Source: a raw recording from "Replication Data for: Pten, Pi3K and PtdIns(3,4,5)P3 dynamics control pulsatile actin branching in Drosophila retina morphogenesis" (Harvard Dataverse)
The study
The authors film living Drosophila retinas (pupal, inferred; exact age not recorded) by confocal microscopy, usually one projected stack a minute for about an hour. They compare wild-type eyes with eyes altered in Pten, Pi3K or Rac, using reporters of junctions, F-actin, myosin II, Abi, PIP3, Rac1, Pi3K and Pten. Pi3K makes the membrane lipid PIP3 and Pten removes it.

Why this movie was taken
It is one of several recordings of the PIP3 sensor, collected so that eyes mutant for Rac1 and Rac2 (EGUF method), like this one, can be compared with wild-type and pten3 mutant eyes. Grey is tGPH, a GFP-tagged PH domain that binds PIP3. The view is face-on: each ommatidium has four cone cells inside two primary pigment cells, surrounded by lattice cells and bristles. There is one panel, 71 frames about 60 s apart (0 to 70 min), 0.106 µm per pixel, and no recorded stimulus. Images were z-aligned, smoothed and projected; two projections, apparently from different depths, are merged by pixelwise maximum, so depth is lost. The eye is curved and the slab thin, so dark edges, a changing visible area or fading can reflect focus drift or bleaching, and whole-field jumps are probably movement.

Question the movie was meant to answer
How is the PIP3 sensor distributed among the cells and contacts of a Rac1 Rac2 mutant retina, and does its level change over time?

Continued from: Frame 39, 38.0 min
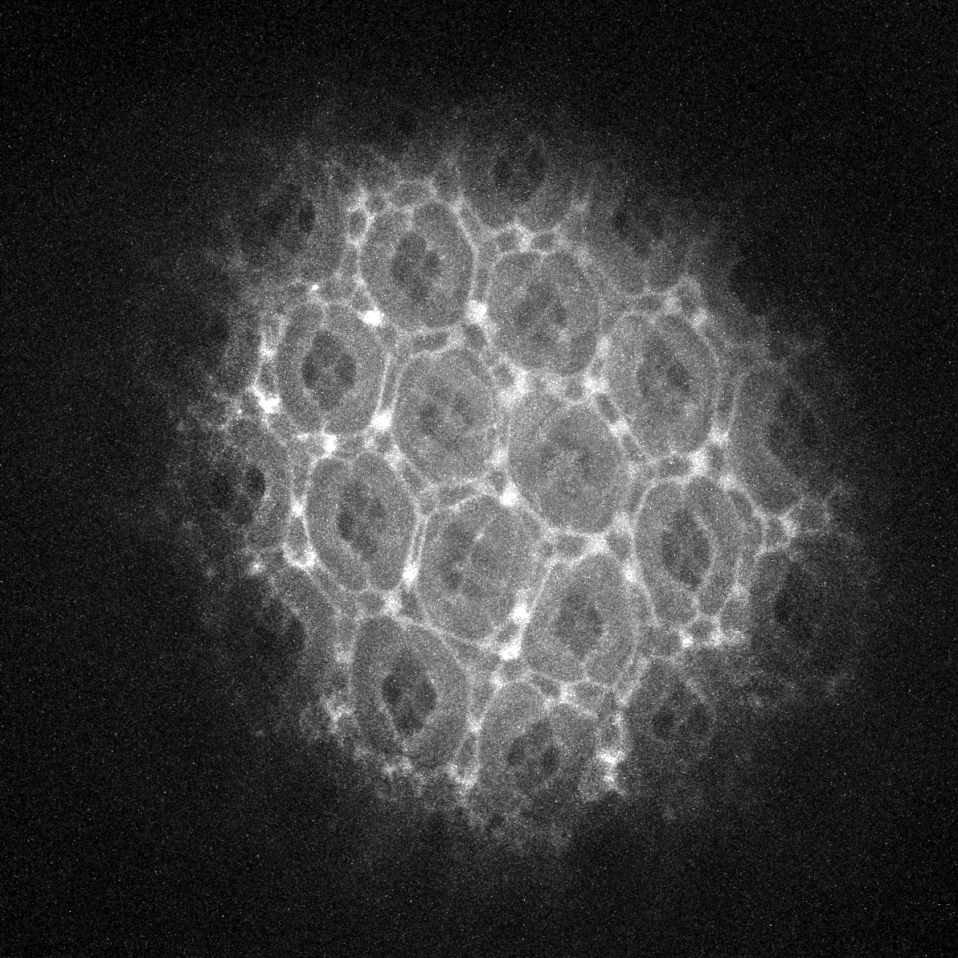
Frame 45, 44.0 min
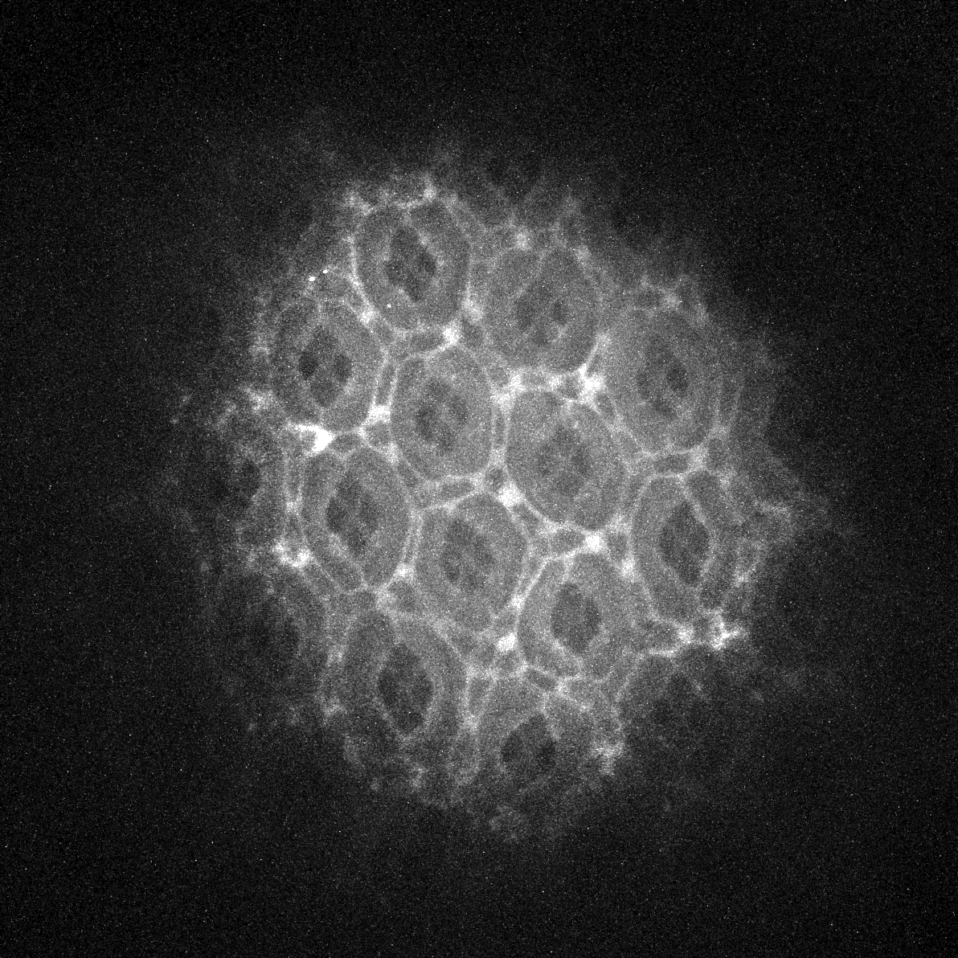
The lattice keeps redistributing tGPH locally, and cell shape may account for part of it. At the lower left, the small cell that had opened into an outline draws back to a compact bright spot by 41–42 min, then weakens by 44. Among the most central ommatidia, a bright meeting point spreads at 42–43 min into sensor around a small dim-centred cell, then partly fills in again by 44. Apices may narrow and widen here, concentrating or spreading membrane, so part of the flicker need not be PIP3 synthesis.

Other sites follow their own timing. A meeting point just right of centre, close to the one that spreads, intensifies at 43–44 min and becomes one of the brightest in the eye. Between the two left ommatidia, a junction that was weak at 40 min brightens sharply by 43 and is brighter still at 44. Farther below centre, sensor fills a strip along one primary–lattice border at 38–40 min and retreats to its lower meeting point by 43. That elongated flare fits local PIP3 retention, but membrane folding or depth could also produce it.

Central cone cells darken and the rim fades as depth drift continues; primary-cell interiors show no bursts. Without Rac1 and Rac2, lattice fluctuation thus persists.

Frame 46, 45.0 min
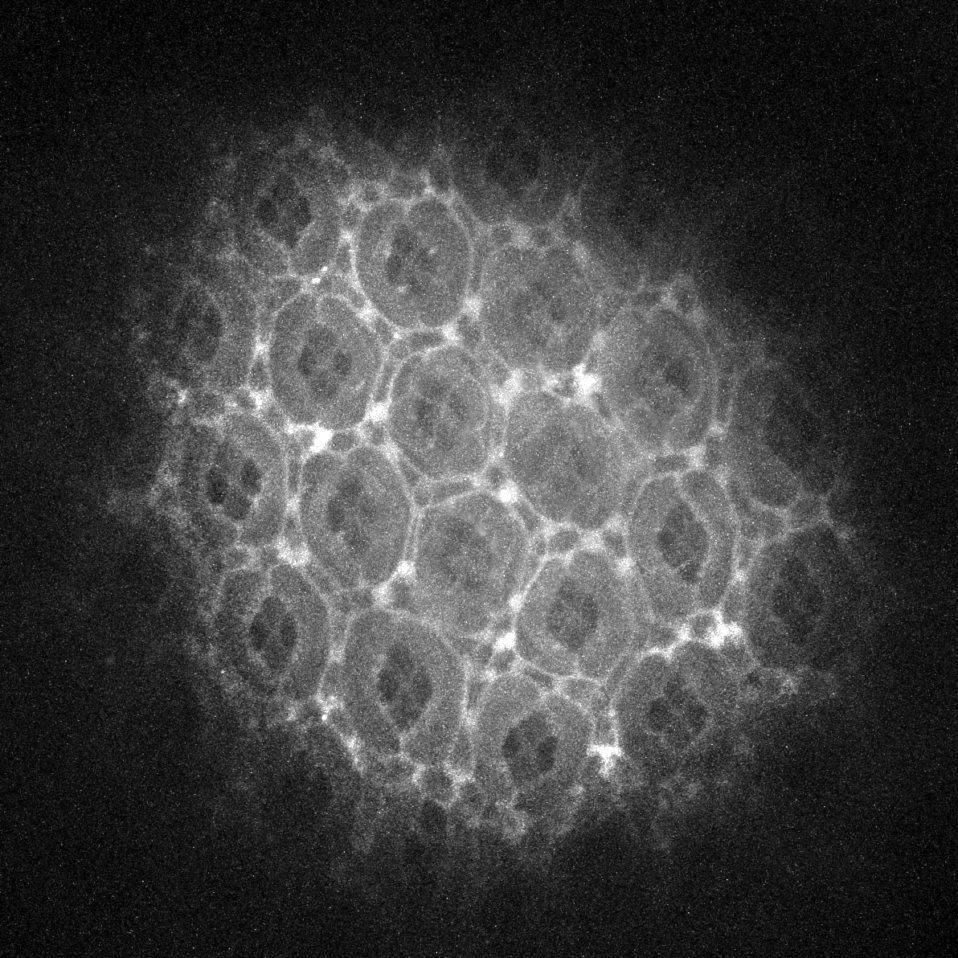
The retina has been resampled deeper again, as at 19 and 29 min, so this minute shows no tissue-wide PIP3 response. Ommatidia around the left, lower and right margins return with cone cells, primary cells and lattice in place, so their fading was neither bleaching nor cell loss. Central cone cells again brighten to nearly match their primary cells, and no neighbours exchange.

The strongest lattice sites survive the step: the junction between the two left ommatidia that flared by 43 min, the site right of centre that intensified at 43–44, and one farther below centre. Their enrichment probably spans some depth, so those flares are less likely to be focus artefacts. The small opened cell between the central ommatidia is blurred by the change of depth, so its shape change cannot be followed across it.

By contrast, a lattice meeting point below and right of centre dims while one at the lower rim brightens. Neither can be separated from the depth change, so local PIP3 turnover needs a fresh baseline.

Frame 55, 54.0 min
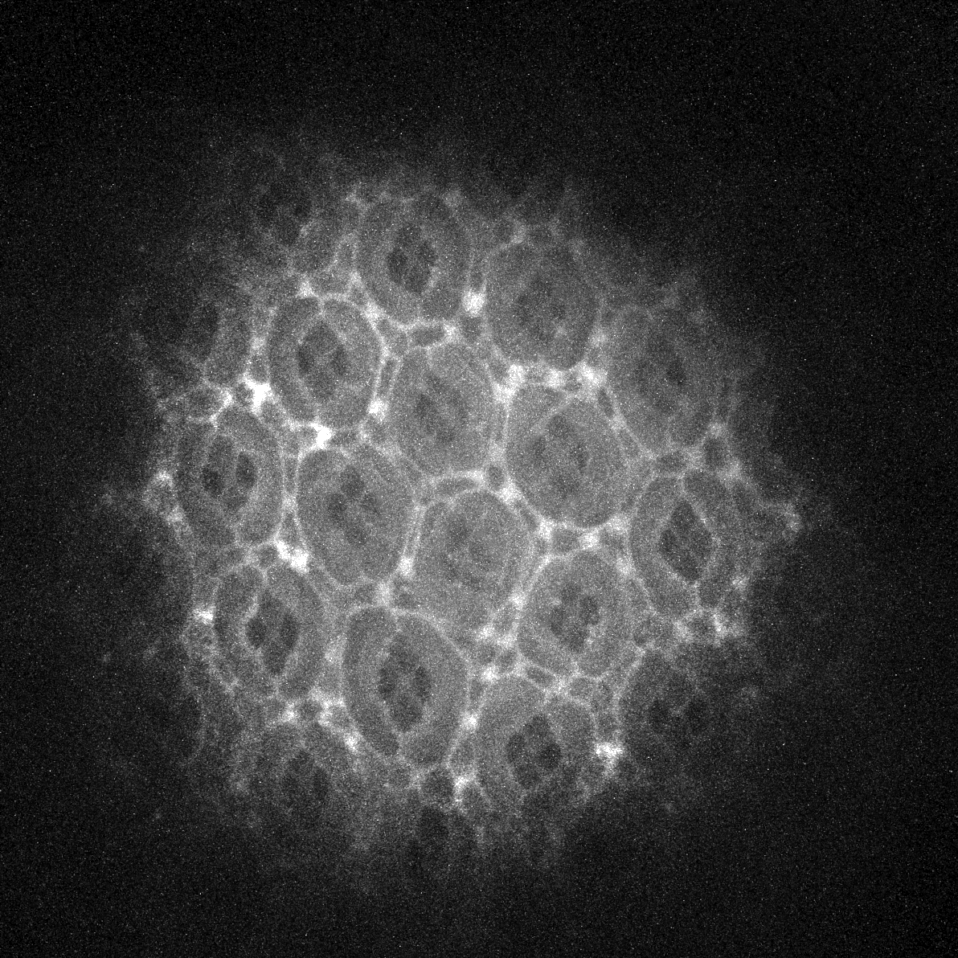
The lattice goes on shifting tGPH between contacts, and individual sites now look recurrent, which fits pulses better than slow PIP3 accumulation. The junction between the two left ommatidia, which flared by 43 min and stayed strong to about 48, weakens at 50–52 and is bright again at 54. On the upper ommatidium's left side, a neighbouring meeting point strengthens at 51–52 and stays bright. Below the lower ommatidium of this pair, a contact peaks near 48 min and fades by 52.

Right of centre, a dominant bright spot gives way by 54 min to smaller spots around little dark-centred cells, as expected if narrow apices reopen. Rac1 and Rac2 are therefore not needed for recurring enrichment, but PIP3 turnover and membrane crowding remain inseparable.

Ommatidia at the lower left come into view while those at the right and upper left fade, so the sampled plane has probably tilted; marginal changes are unreliable. Primary-cell interiors still show no bursts, and neighbours have not exchanged.

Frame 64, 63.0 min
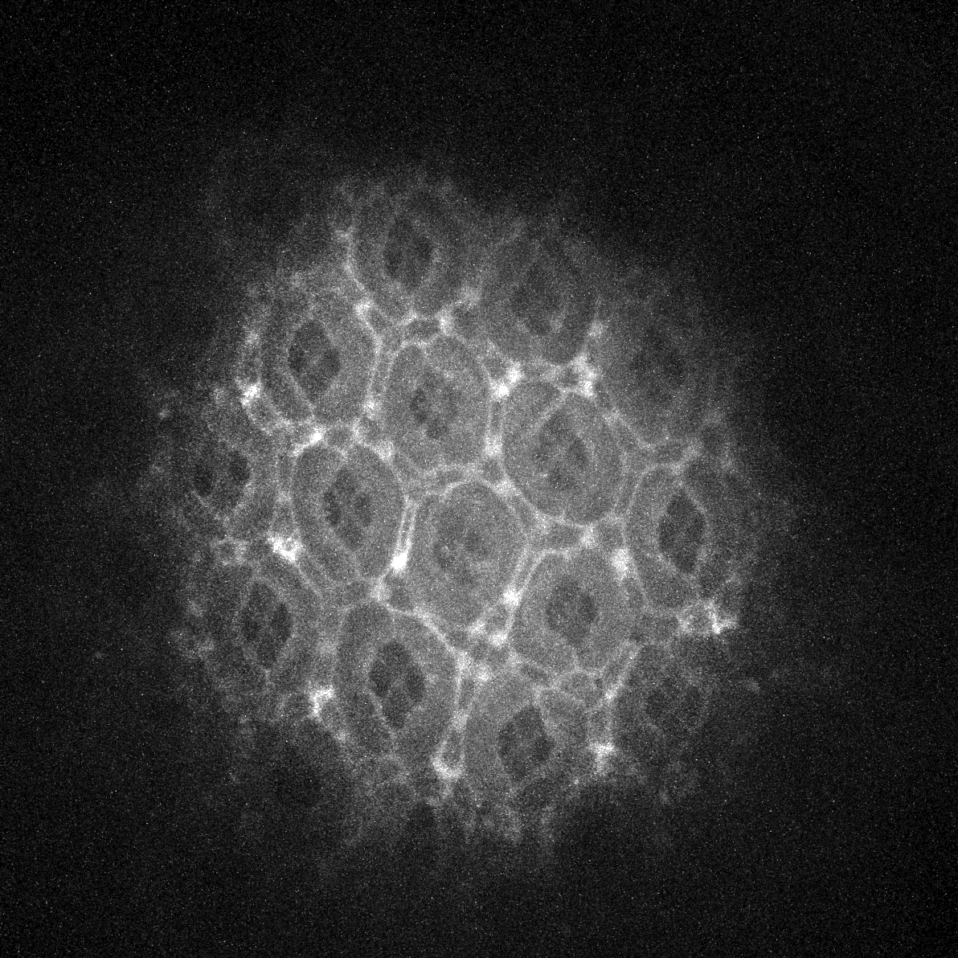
The lattice keeps shifting tGPH from contact to contact, now along whole borders as well as at meeting points. The recurrent junction between the two left ommatidia is strongest at about 56–57 min and weakens by 62, completing another pulse. Meanwhile, sensor builds along the upper-right primary–lattice border of the ommatidium below it and to the right, from a short bright stretch at 57–58 min to a long strip by 62–63. In the thin lattice cell between the left-central and central ommatidia, both long borders sharpen and the lower end becomes very bright by 63.

Such elongated enrichment is less easily explained by an apex collapsing to a point, so local PIP3 retention without Rac1 and Rac2 remains plausible. However, central cone cells darken and the rim fades, so apical drift may be sharpening these borders. A compact site at the left opens around a small dark centre by 63 min, probably an apex widening and spreading its membrane.

Primary-cell interiors still show no bursts.

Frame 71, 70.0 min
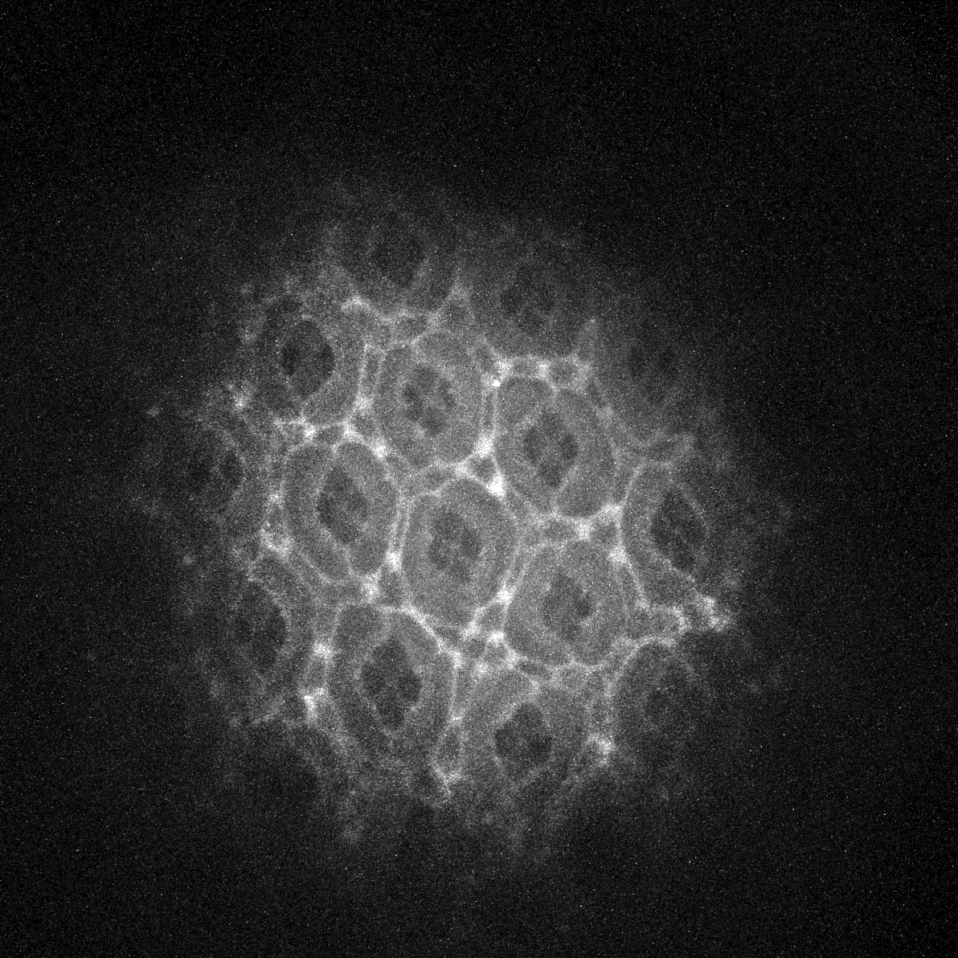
The lattice ends the recording still shifting tGPH between contacts, with several concentrated sites now spreading out. The very bright lower end of the thin lattice cell between the left-central and central ommatidia weakens from 65 min. At the upper right, compact bright spots resolve by 68–70 min into a row of small dark-centred cells, and the opened site at the left widens and dims. Relaxing apices would spread membrane this way, although slightly more apical sampling could also reveal the outlines.

Other contacts gain sensor: a strip along the lower left of the right-central ommatidium peaks near 66 min and subsides, while the meeting points around a small lattice cell above and right of the central ommatidium brighten by 70.

Rim fading and darker central cone cells show continuing drift, so a tissue-wide PIP3 trend cannot be read. Over 70 minutes, without Rac1 and Rac2, enrichment at lattice contacts persists and fluctuates locally, without bursts in primary-cell interiors. Whether this reflects PIP3 turnover or membrane crowding, or differs from wild type, remains open.

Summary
In this Rac1 Rac2 mutant retina, the PIP3 sensor tGPH marks primary–lattice and lattice–lattice contacts, most strongly where several lattice or bristle-group cells meet. Primary cells carry a diffuse signal, probably mostly unbound cytoplasmic sensor. Pi3K makes PIP3 and Pten removes it, so local turnover could make contacts flicker; narrowing apices could do so too, by crowding membrane together.

Over 70 minutes, individual lattice sites rose and fell over several minutes, often oppositely to nearby sites. One site flared by 10 min and had weakened by 18; another lost most of its bright area between 10 and 11. The junction between the two left ommatidia was weak at 40 min, bright at 43–48, weak at 51, brightest at 56–57 and weaker by 62. Border strips brightened at 38–40 and 62–63 min. Some compact spots opened into small dark-centred cells, notably by 36–38 and 68–70 min. I saw no neighbour exchange or bursts in primary-cell interiors. Refocusing steps at 19, 29 and 45 min interrupted slow drift toward the apical surface.

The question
The movie answers this partly. Distribution is clear: tGPH enrichment at lattice contacts and meeting points is visible at 0 min and remains at 70, while primary cells are diffuse and cone-cell signal varies with depth. Local change is also well supported, especially by opposite changes at 13–16 min and the repeated dips and recoveries of one junction at 40–65 min.

For the whole field, a trend is not readable, because the 18–19, 28–29 and 44–45 min pairs show that depth alone changes cone-cell signal and rim visibility. For the three most central ommatidia, similar depths can be compared. Just after each refocusing step, mean lattice signal is about 1.25–1.3 times primary-cell signal, so there is no sign of lasting accumulation between 19 and 47 min. Lattice contrast is lower in the first minutes, but the sampled plane was probably deeper then. Their primary-cell signal falls only about 13% in 70 minutes, which bleaching could explain.

Whether local changes reflect PIP3 or membrane density is unresolved. Compared with two wild-type recordings of the sensor, the brightest sites here and in two other Rac1 Rac2 recordings stay in place longer, and wild-type flares more often run around small lattice cells. This is suggestive only, because wild-type cells also shift more and the recordings differ in projection.

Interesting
1. One lattice junction pulses repeatedly, with deep dips at about 40, 51 and 65 min. This could reflect a local Pi3K–Pten cycle or a contractile cycle that does not need Rac1 and Rac2. Confidence is moderate for recurrence and low for a fixed period. Fixed-depth imaging with a membrane marker and myosin II, plus acute Pi3K inhibition, would test it. The related GTPase Mtl might substitute, so triple mutants are worth trying.

2. Small cells switch between compact bright spots and dark-centred outlines, as at 36–44 min. Apical narrowing may concentrate sensor without new PIP3. In the two wild-type recordings, however, E-cadherin is not raised where tGPH is brightest, so crowding of junctions is unlikely to explain flares there. Confidence is moderate for the shape change, because depth drift can mimic opening, and low for the cause in the mutant. Comparing tGPH with a non-binding PH mutant or a general membrane marker, alongside apical area, would separate these.

3. Bright sites may turn over more slowly without Rac1 and Rac2: overlap of the brightest sites after five minutes, corrected for chance, was about 0.76–0.84 in three mutant recordings and about 0.5 in two wild-type ones. If Rac output helps end or move each PIP3 flare, losing it would prolong them. Confidence is low, because the wild-type E-cadherin pattern also shifted about as much, so cell movement could produce the difference. Scoring flare duration on individually tracked contacts, at matched age and depth, would test it.

4. Fluctuation appears largely confined to lattice contacts, with no bursts in primary-cell interiors. Lattice cells may have more active PIP3 turnover or contractility. Confidence is moderate for the pattern and low for the cause, since shared borders cannot be assigned to one cell. Expressing the sensor in single-cell clones, with Pi3K and Pten reporters, would show which side changes.

